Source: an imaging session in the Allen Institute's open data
# Inhibition in the gap: in a resting mouse, interneurons of visual cortex surge after the picture has gone

A picture appears for a quarter of a second and vanishes. If the mouse is running, most inhibitory neurons in its primary visual cortex respond while the picture is there. If it is sitting still, most respond weakly, and something else happens. Activity sinks, and a quarter of a second after the screen has gone blank it jumps up again. This late burst runs through every depth recorded, but it stands out most clearly in a few dozen cells, most of them in and just below layer 1. At rest, these are about three times as active in the burst as during the picture that triggered it.

A second small group of interneurons does nearly the opposite: it follows the pictures, whether the mouse moves or not, and largely stays out of the burst. Between these extremes lies a majority whose timing depends on what the animal is doing. All of this comes from one session in one mouse.

## The circuit and the experiment

Cortical inhibition comes from several families of cells. Parvalbumin cells inhibit the cell bodies of pyramidal neurons. Somatostatin cells inhibit their dendrites, and also most other interneurons. VIP cells mainly inhibit somatostatin cells. Neurogliaform cells, common in layer 1, deliver slow inhibition to the topmost dendrites. Here all the families carried the calcium indicator jGCaMP8s, so they could be watched together but not told apart. Every family name given to a cell below is a guess.

The recording covers 480 interneurons in a column 400 µm wide, at eight depths from 42 to 310 µm, sampled about 11 times a second. Activity is given as a percentage of each cell's baseline fluorescence. "Burst" means a sharp, shared rise in calcium; single spikes were not resolved.

The mouse, a female nearly four months old, had learned to lick for water when a repeating picture changed. Pictures came every 0.75 s for an hour, and about 3% were left out. In this protocol, this is the session that introduces eight unfamiliar photographs. Five minutes of blank grey screen came before and after the task, and a film closed the session.

For 52 minutes the mouse caught 125 of 157 changes (80%), with a median reaction time of 0.45 s, though it also licked at 17% of the repeats it could have mistaken for a change. Then it stopped and ignored the last 44 changes. It ran only in short bouts. This allows a comparison of 1,407 repeated pictures seen at rest with 393 seen while running faster than 3 cm/s, all without licking.

## 1. At rest, a pause and a burst follow the picture

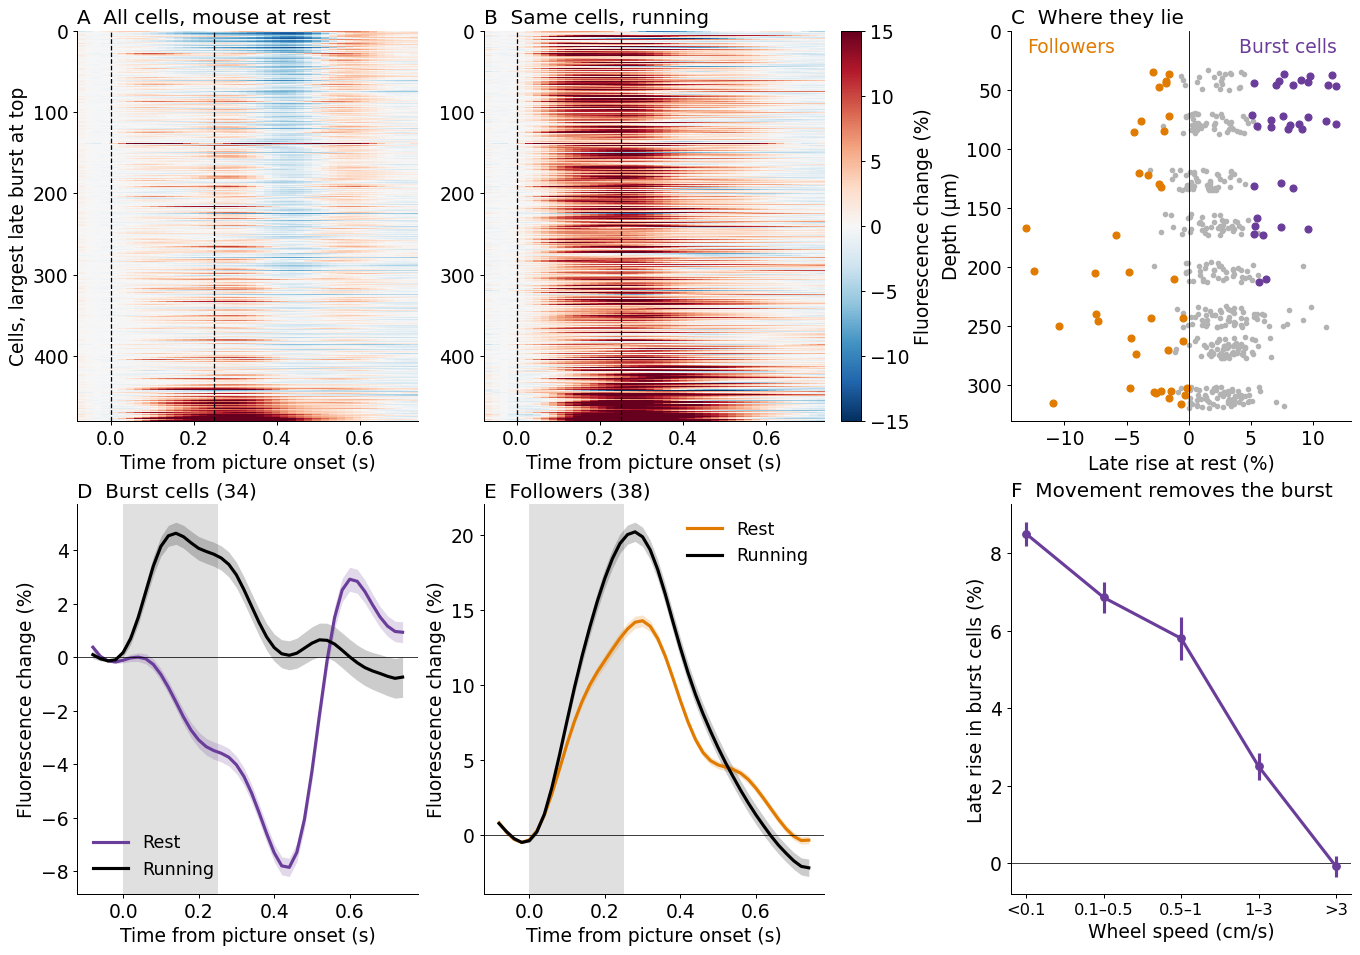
Panel A shows the resting pattern, with dashed lines marking the picture. Most cells dip after the picture and then recover abruptly. In at least 67 cells this late rise exceeded 5%, a size no cell reached at randomly chosen times. In 34 of them it was also at least twice the rise in the surrounding mesh of axons and dendrites, the neuropil, and typically four times. I call these 34 the burst cells.

Their fluorescence reached its trough 0.43 s after picture onset, climbed fastest at 0.51 s and peaked at 0.61 s (panel D). The rise averaged 8%, and was the same on trials not used to pick the cells. For seven of the eight pictures the peak fell between 0.59 and 0.62 s. The size was much less fixed than the timing. It exceeded 10% after 40% of pictures, and it varied together in the two most superficial planes (r = 0.84).

Those two planes, at 42 and 78 µm, held 23 of the 34 burst cells (panel C). But the definition favours the surface, because the deep neuropil itself rose by 4%, against about 2% near the top. Of all 67 cells with a large rise, 42 lay deeper; such cells made up 24% of the top two planes and 11% of the others. From picture to picture, the rise in deep cells closely tracked that at the surface (r = 0.85), so the burst is an event of the whole recorded column. Movement of the brain is an unlikely cause. The burst was intact with the wheel motionless, and nearly nine in ten cells brightened together, whereas a shift of focus would brighten some and dim others.

Other work offers a possible mechanism. Visual stimuli can set off 3–5 Hz swings of membrane potential in the visual cortex of awake mice (Einstein et al., 2017), and such rhythms have been tied to the loop between thalamus and cortex (Nestvogel and McCormick, 2022). The late burst may be one beat of that rhythm, a rebound after a pause. If so, it is heavily damped. When the next picture was omitted, there was at most a faint echo near 0.85 s, about a quarter the size, and no third beat. Because picture duration never varied, a delayed response to the picture's disappearance fits equally well.

## 2. In running, the burst disappears and the picture response grows

The burst shrank steadily as the wheel turned faster, from 8.5% when almost motionless to 2.5% at 1–3 cm/s and nothing above that (panel F). Meanwhile the burst cells' response during the picture changed sign, from −2.8% at rest to +3.8% in running. Some of that resting decline is calcium clearing from the previous burst. Estimates of firing, which allow for this decay, still put all 34 cells higher in the late window than during the picture at rest. In running the two windows were about equal.

The rest of the population shifted too (panel B). The number of cells with a picture response above 5% rose from 51 to 336, and the average response from 1.2% to 7.8% (0.4% to 4.8% with the neuropil subtracted in full). Requiring stillness throughout a picture exaggerates this contrast, since it excludes pictures that provoke a lick. Judged only by what the mouse was doing beforehand, the responses were 3.2% and 7.0%, and the bursts 6.2% and 0.6%.

The gap lost its pulse but did not fall quiet. The population's level there was about 30% in running against 10% at rest, and overall activity rose with running in 381 cells and fell in 42. The suppressed cells were mostly superficial, with 35 at 164 µm or shallower, and they included about half the burst cells. These also tended to fall during the little running that occurred on the blank screen, from about 20% to 7%, so their suppression is more than the loss of picture-triggered bursts. The other burst cells rose with running in both settings, which suggests that the group holds more than one kind of cell.

Stillness mattered more than interest in the task. The resting burst was 7.7% after the mouse quit and 7–10% for most of the time it was working. The exception was the first five minutes with the new pictures, when it was 4%. Familiar stimuli are known to evoke stronger 5 Hz oscillations (Gao et al., 2021), but this early difference was marginal, and initial excitement would explain it too.

Interneuron subtypes that favour resting, oscillating states express more inhibitory acetylcholine receptors, and they include parvalbumin basket cells and one neurogliaform subtype (Bugeon et al., 2022). My guess is that the superficial burst cells suppressed by running are of that neurogliaform kind, and that the arousal accompanying movement both damps them and takes the thalamus out of its rebounding mode.

## 3. A minority follows the picture in either state

Thirty-eight cells responded strongly to pictures at rest and had no net late rise. These followers peaked at 0.29 s, with responses averaging 11% at rest and 15% in running (panel E). Running thus added a little less to their response than to the average cell's; what sets them apart is that they respond without it. They had preferences, and only about half responded by more than 5% to all eight pictures. They occurred at every depth, and they form the end of a continuum, not a sharply separate class.

Followers depended on having something to look at. With the mouse at rest, their mean level was 20% in the last minutes of the task, 2% on the blank screen that followed and 30% during the film. The contrast was much weaker at the start of the session, with 9% on the opening blank and 10% early in the task.

Somatostatin cells are the natural candidates, because they pool local pyramidal activity and respond well to large stimuli (Adesnik et al., 2012). Against this, nine followers lay in the top two planes, where somatostatin cell bodies should be scarce. The group is probably mixed.

## 4. The burst cells also surge with nothing on the screen

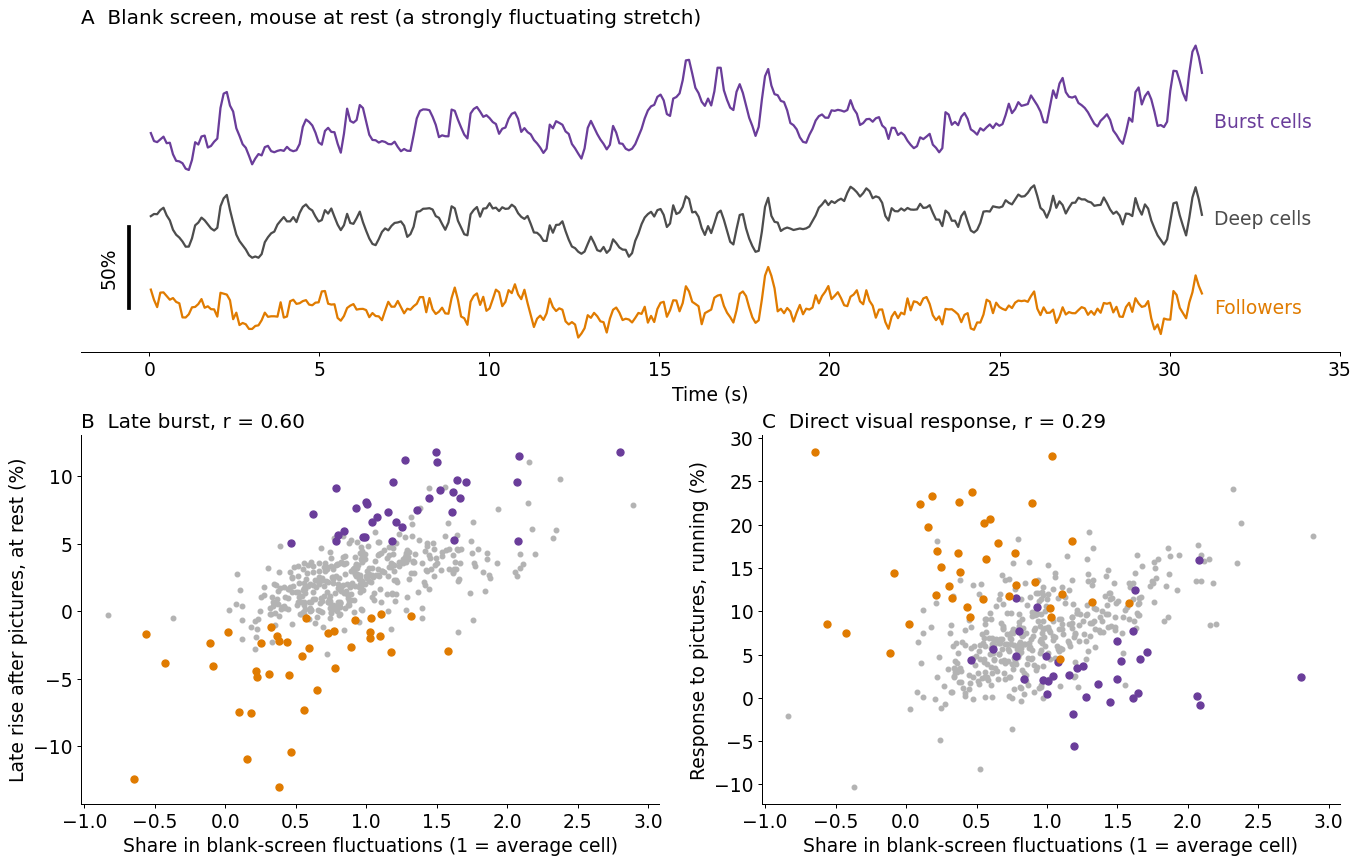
In front of a blank screen, the resting mouse's burst cells still jumped together, at irregular intervals, about 25 times a minute both before and after the task. Panel A shows a particularly lively stretch. In an average jump, burst cells rose by 15%, deep cells by about half as much and followers by only 3%. Pairs of burst cells in different planes had correlations of 0.33–0.37. Pairs of one burst cell and one follower had almost none (−0.03 to 0.04).

With pictures flashing, jumps of the same size came 50 times a minute, and 64% of them fell within the fifth of the cycle between 0.45 and 0.60 s. The pictures seem to trigger and time an event that the circuit already produces by itself.

The membership was similar as well. The more a cell joined the population's fast spontaneous fluctuations, the larger its late burst (r = 0.60, panel B). This held in both blank periods, and with the neuropil signal subtracted in full. The direct visual response was a poorer match (r = 0.29, panel C), but only because of the two extreme groups. Among the remaining cells both matches were about 0.6. So most interneurons may draw on one common source of excitation for all three kinds of activity, while burst cells lean towards internally generated events and followers towards vision.

One might expect a wave of inhibition just before the next picture to blind the animal to it. There was no sign of that, although so few changes could hide a difference of about 12 percentage points. The mouse caught 79% of 57 changes that came after a large burst and 80% of the other 100, and reaction time was unrelated to burst size. Followers did respond less after a large burst (9.4% against 12.8%), but they had already responded less to the picture before it (9.9% against 11.8%). Much of the link therefore probably reflects a shared state of lower responsiveness.

## 5. One picture quiets more than half the interneurons

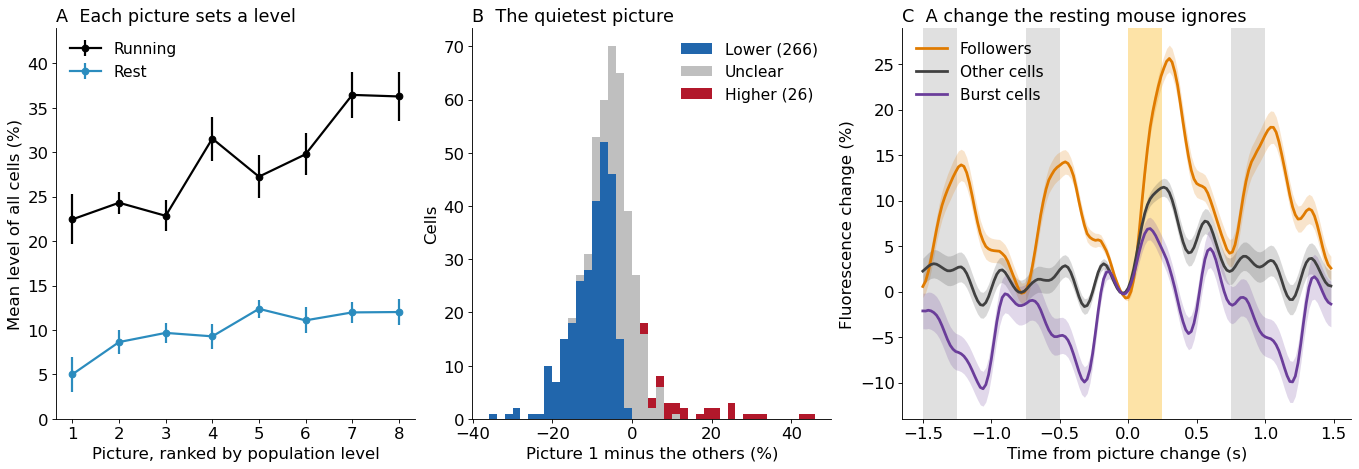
The eight photographs are designed to match in luminance, yet the level of the inhibitory population depended on which was showing (panel A). The mean ranged from 5% to 12% at rest and from 22% to 36% in running. After allowing for running, licking and time, the spread was 9 percentage points, whereas shuffled picture labels rarely gave more than 5. The pattern repeated between the two halves of the hour. These cells are far from indifferent to content: together they identified the picture on more than 99% of held-out presentations.

At the top of the range, two pictures each raised about 200 cells above their level for the others. The quietest picture reached more cells still. Compared with the other seven, it lowered the activity of 266 cells and raised that of only 26 (panel B). With the neuropil subtracted in full, the counts were 225 and 32. The effect outlasted the picture. At the end of the grey gap the resting population sat at 4%, against 9–12% for the other pictures.

Fourteen of the 26 excited cells were followers, although followers make up only 8% of the population. Somatostatin cells inhibit the other interneuron families (Pfeffer et al., 2013), and in auditory cortex they tightly control layer 1 cells (Abs et al., 2018). A picture that recruits a few of them strongly could therefore quiet many others. This remains a guess. Followers as a group were about as active for a second picture that did not quiet the population, and across all eight they were not reliably opposed to the other cells (r = −0.25). The quiet picture might simply supply less excitation to this patch of cortex.

## 6. A different picture breaks through the resting pattern

The weak resting response is largely a consequence of repetition. Across all 206 changes, the new picture evoked an average response of 14%, against 2.5% for the repeat just before it (9% against 1% with the neuropil subtracted in full). The response was significantly larger in 455 cells and smaller in two.

Licking and reward were not needed. For 51 changes that the mouse sat through without moving, the response was 10% against 2% (panel C, with the change in yellow). Even the burst cells now responded during the picture, by +4.7% instead of −2.7%, and then produced their late burst as well. The effect lasted about one presentation; by the third showing the population response was 3.5%. Followers depended least on history, responding with 19% to the change and 11% to the repeat.

The change response did not fade as the pictures became familiar, staying at 15–17% for detected changes through the hour. Detected changes gave larger responses than those missed while the mouse was working (16% against 11%), but movement could account for that.

The simplest mechanism is adaptation of the excitatory inputs that each picture uses. A different picture would arrive through rested inputs, able to drive the interneurons even in a still, uninterested animal.

## 7. When a picture is omitted, cells head for their blank-screen level

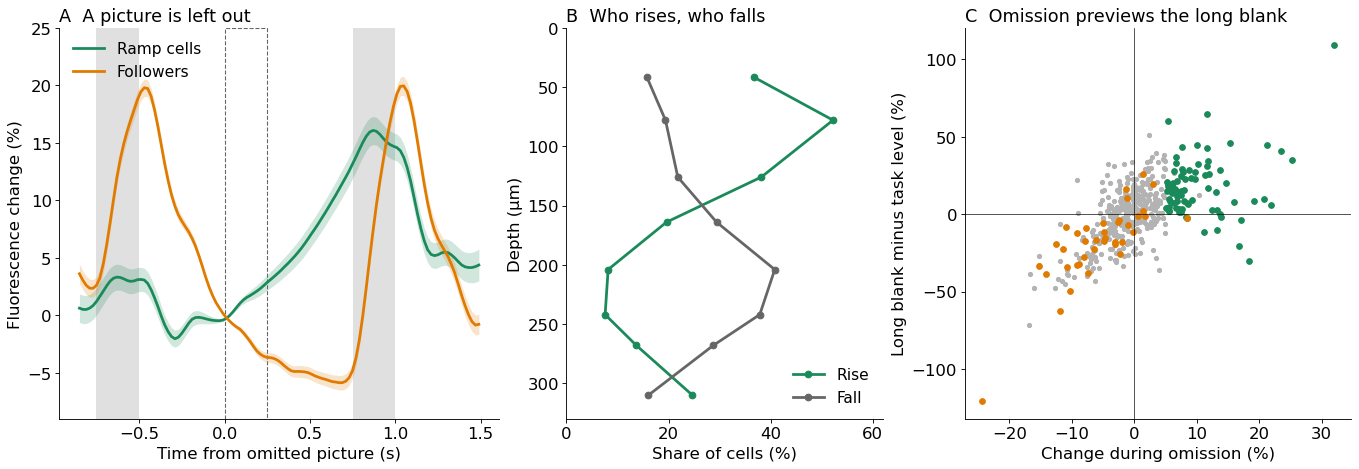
During the 155 omissions, 119 cells increased their activity and 125 decreased it, leaving the population average almost unchanged. The 82 with rises above 5% climbed steadily, by 10% on average, until the next picture arrived (panel A). Followers sank over the same interval. Rising cells made up 70 of the 160 in the top three planes but only 9 of the 115 at 204–242 µm, and they became more common again at 310 µm (panel B). The ramp was 8% at rest and 15% when the mouse was moving.

Ramps like these are known from VIP cells, and the mostly superficial position and strong running responses of these cells fit that identity. But VIP cells were reported to ramp with familiar pictures and hardly at all with new ones (Garrett et al., 2020). Here, with nominally new pictures, the ramp was 9% in the first 20 minutes and 11% in the last 20, although the 11 omissions of the first five minutes gave only about 5%. A more sensitive indicator, the presence of other interneuron families or earlier exposure to the pictures could explain the difference.

The ramp need not signal a broken expectation. The same cells were more active during minutes of blank screen, when no picture was due, than during the task. At rest their level was 28% on the closing blank against 11% late in the task, and 19% on the opening blank against 6% early in the task. Across all cells, the change during an omission predicted the change on the long blank (rank correlation 0.61 for the closing blank, shown in panel C, and 0.40 for the opening one). The ramp also persisted, at 7%, after the mouse had quit.

The likely reading is that the stream of pictures holds these cells down, and an omission shows the start of their recovery. A study of passively stimulated mice likewise attributed cortical ramps to relaxation after the stimulus (Huang et al., 2026). An added contribution from expectation cannot be excluded with a single fixed interval.

## What this adds up to

In this column, interneurons were recruited at three different moments. Followers responded during the picture, joined by most other interneurons when the mouse ran or the picture changed. Burst cells, and more weakly most of the population, surged in the gap when the mouse was still. Ramp cells, nine of which were also burst cells, climbed when the pictures stopped, while as many other cells sank.

What this does to pyramidal neurons was not recorded, and pupil size was not available to separate movement from arousal. If the ramp cells are VIP cells, their climb may release pyramidal dendrites from inhibition rather than add to it. If the superficial burst cells are neurogliaform, the topmost dendrites of a resting mouse receive a pulse of slow inhibition between pictures, and that pulse disappears with a few steps on the wheel.

